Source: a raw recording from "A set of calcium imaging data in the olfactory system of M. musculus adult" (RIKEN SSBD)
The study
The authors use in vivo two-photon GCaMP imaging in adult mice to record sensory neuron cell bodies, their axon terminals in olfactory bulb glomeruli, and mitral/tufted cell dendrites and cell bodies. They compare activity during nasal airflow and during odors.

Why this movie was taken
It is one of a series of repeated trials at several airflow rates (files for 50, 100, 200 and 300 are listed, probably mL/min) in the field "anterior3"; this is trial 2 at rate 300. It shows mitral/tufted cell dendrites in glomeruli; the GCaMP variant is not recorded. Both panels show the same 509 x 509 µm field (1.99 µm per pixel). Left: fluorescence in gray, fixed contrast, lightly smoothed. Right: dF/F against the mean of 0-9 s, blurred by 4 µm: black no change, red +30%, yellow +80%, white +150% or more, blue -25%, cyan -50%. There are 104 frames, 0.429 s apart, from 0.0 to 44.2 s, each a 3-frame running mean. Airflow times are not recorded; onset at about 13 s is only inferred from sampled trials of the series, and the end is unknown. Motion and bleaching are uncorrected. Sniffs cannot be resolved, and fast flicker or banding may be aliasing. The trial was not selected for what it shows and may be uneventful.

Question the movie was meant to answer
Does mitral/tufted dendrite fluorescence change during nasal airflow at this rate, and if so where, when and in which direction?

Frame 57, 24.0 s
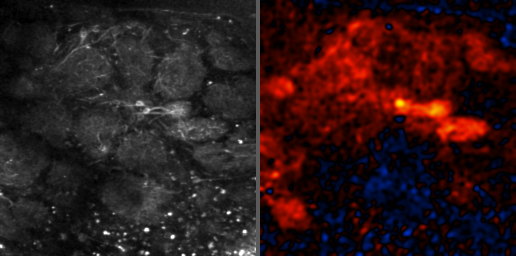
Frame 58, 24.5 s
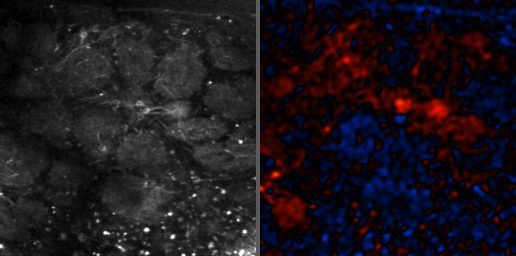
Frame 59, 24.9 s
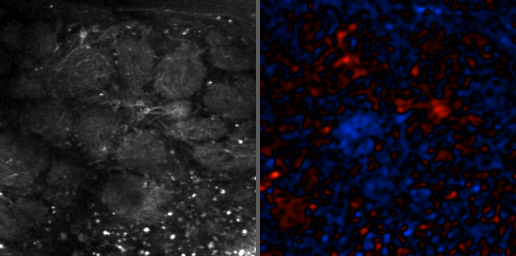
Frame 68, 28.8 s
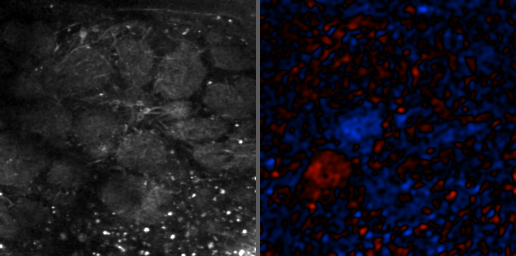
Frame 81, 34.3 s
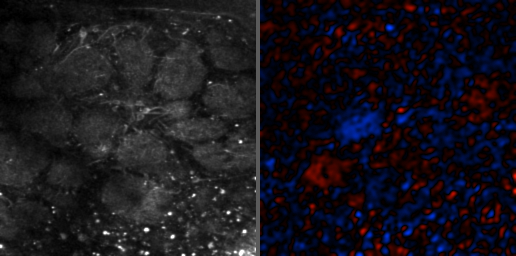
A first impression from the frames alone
A single glomerulus becomes active alone about 4 s after the shared decline began and stays active for about 8 s. Seen: tuft calcium is faint at 27.5 s, fills the outline at about 10% by 28.8 s, holds at about 7-12%, and falls close to baseline by 36.0 s while neighbours on the same scan lines stay near baseline. The notes report the same delayed rise in all compared trials, and earlier after weaker flows. Known: a brief input would decay within about a second or so. Inference: calcium entry is sustained and stimulus-locked but late. Release from inhibition, a delayed sensory off-response, or slow odor clearance reaching one receptor type are all possible. Earlier onset after weaker flows, where the shared response fades sooner, would suit release from lateral inhibition.

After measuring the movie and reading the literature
One glomerulus lights up after the airflow response
In six of six trials in one mouse field, a single cluster of smell-circuit dendrites became active a second time, for several seconds, late in the recording when the common response to nasal airflow had ended or was ending; what causes it was not tested.

Mitral and tufted cells send dendrites into glomeruli, each fed by one odorant receptor type. In this trial nearly every glomerulus brightens at about 13.3 s and the shared response collapses at about 24 s. One small glomerulus then brightens again.

The cause cannot be tested here: there are no flow or breathing traces, no blank trials, no varied airflow duration and no matching sensory-terminal images.

The second bout is real. It climbs from -3% at 24.9 s to about 22% at 30.5 s and half-falls at 33.9 s, while its surround and the same scan lines stay near zero. It occurs in six of six movies. Given a free choice of late window, none of 400 equal masks elsewhere beat it in any movie, by a wide margin in four (300 and 200) and narrowly in two (100 and 50); before airflow it never exceeded 3.0%. Motion was sub-pixel. The three-frame averaging blurs onset slightly but cannot create a rise lasting several seconds in one outline.

Two corrections apply. The glomerulus also took part in the first response, and it is solitary only at high flow: at 100 and 50 a neighbour rises about as much, later.

Timing is less certain. Half-rise is near 24.0, 24.9, 26.6 and 26.2-27.5 s at rates 50, 100, 200 and 300, with one trial at each of the first three, so the earlier onset at weak flow is seen but thinly supported. The reader linked this to earlier fading of the other glomeruli. That fits poorly in one way: at 100 and 50 the others had faded by 17-19 s, 6-7 s before the bout, against 2-3 s at high flow. A common event near 24 s, an abrupt drop in five movies and a lifting of the field at 50, suggests the flow ended then and that the bout is an OFF-type response. I hold this at about 50%.

Three measurements count against it. The delay from that event is not fixed (SD 1.4 s). At 50 a fitted ramp starts at 21.8 s, before the event. And half-rise correlates equally with flow rate and with fade time. Release from inhibition, or a slow response timed from flow onset, therefore remain possible. Within the OFF reading, ambient odor, breathing, sensory OFF firing and bulb rebound are all untested.

The nearest paper opened, PMC3578271, found OFF responses to odor in 2% of responding glomerular regions and showed offset locking by varying duration. PMC3610170 warns that sniff bursts at offset can mimic them. What is left as new is a repeatable late bout with airflow alone in mitral/tufted dendrites of one glomerulus. The probable source paper could not be read, so absence from print is weakly established.

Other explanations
1. Release from lateral inhibition or recovery after the shared response fades (the reader's idea), about 25%. For: earlier after weaker flow; half-rise correlates with fade time (rho 0.83, n = 6); the ramp fit at 50 starts before the 24 s event. Against: interval from fade is 2-3 s at 200-300 and 6-7 s at 50-100; the target was above baseline, not suppressed, at 18-23 s in the 300 and 200 trials (+19 to +23%).
2. A late response timed from airflow onset or with variable timing of its own, about 20%. For: half-rise spans only 24.0-27.5 s in all trials; duration was never varied, so onset-locking with a long delay cannot be refused. Against: the field-wide event near 24 s gives a simpler marker.
3. Within the OFF reading, the mechanism is open: ambient odor reaching one receptor type when flow stops, a change in breathing, a sensory OFF response, bulb rebound, or loss of flow-tied inhibition. PMC3610170 (opened) reports larger, faster sniffs at odor offset giving apparent OFF responses in awake mice. None tested.
4. Spontaneous bout, under 3%: 6 of 6 at similar time, pre-airflow maximum 3.0%.
5. Motion, focus, averaging or display artefact, about 2%.

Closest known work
PMC3578271 (opened), the nearest: in mouse, 3% of responding juxtaglomerular cells and 2% of 91 responding glomerular regions had OFF responses, and for a shown OFF cell latency tracked odor duration, proving offset locking. Same: calcium rise after stimulus end in rare glomeruli. Differs: odor and not airflow; synthetic dye and not mitral/tufted dendrites; locking proven there and only inferred here. It also reports rebound firing in 4 of 7 odor-inhibited cells. Left as new: a late mitral/tufted bout of one glomerulus with airflow alone, earlier at weaker flow.
PMC3610170 (opened, passages): mitral/tufted glomerular imaging; offset responses can come from sniff bursts.
PMC8059884 (opened, passages): prolonged and slow-facilitating glutamate input; little evidence for lateral or feedforward suppression.
PMC13116878 (opened, passages): airflow drives basal glomerular activity; cites Iwata 2017 for airflow responses in about 50% of sensory and 80% of mitral glomeruli.
PMC6397952 (abstract only): mitral/tufted cells selective for concentration decrements.
PMC5719977 (opened for offset and rebound, no match).

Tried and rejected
- Drift, same-row or surround brightness: rejected.
- Chance placement: rejected in 6 of 6, narrowly at 100 and 50.
- A fixed delay from the fading of other glomeruli: 2-3 s against 6-7 s, though rank correlation does not separate it from flow rate.
- A fixed delay from the 24 s event: also not found (SD 1.4 s), and ramp start at 50 precedes it.
- Strict solitude: fails at 100 and 50; the below-right glomerulus reaches 3.9 and 5.5 baseline SD at 26-34 s.
- 3-SD onset gave 30.0 s for 200_4 and 23.2 s for 50_4; ramp fits at 200-300 sat on their lower bound. Half-rise was kept as the least fragile measure.

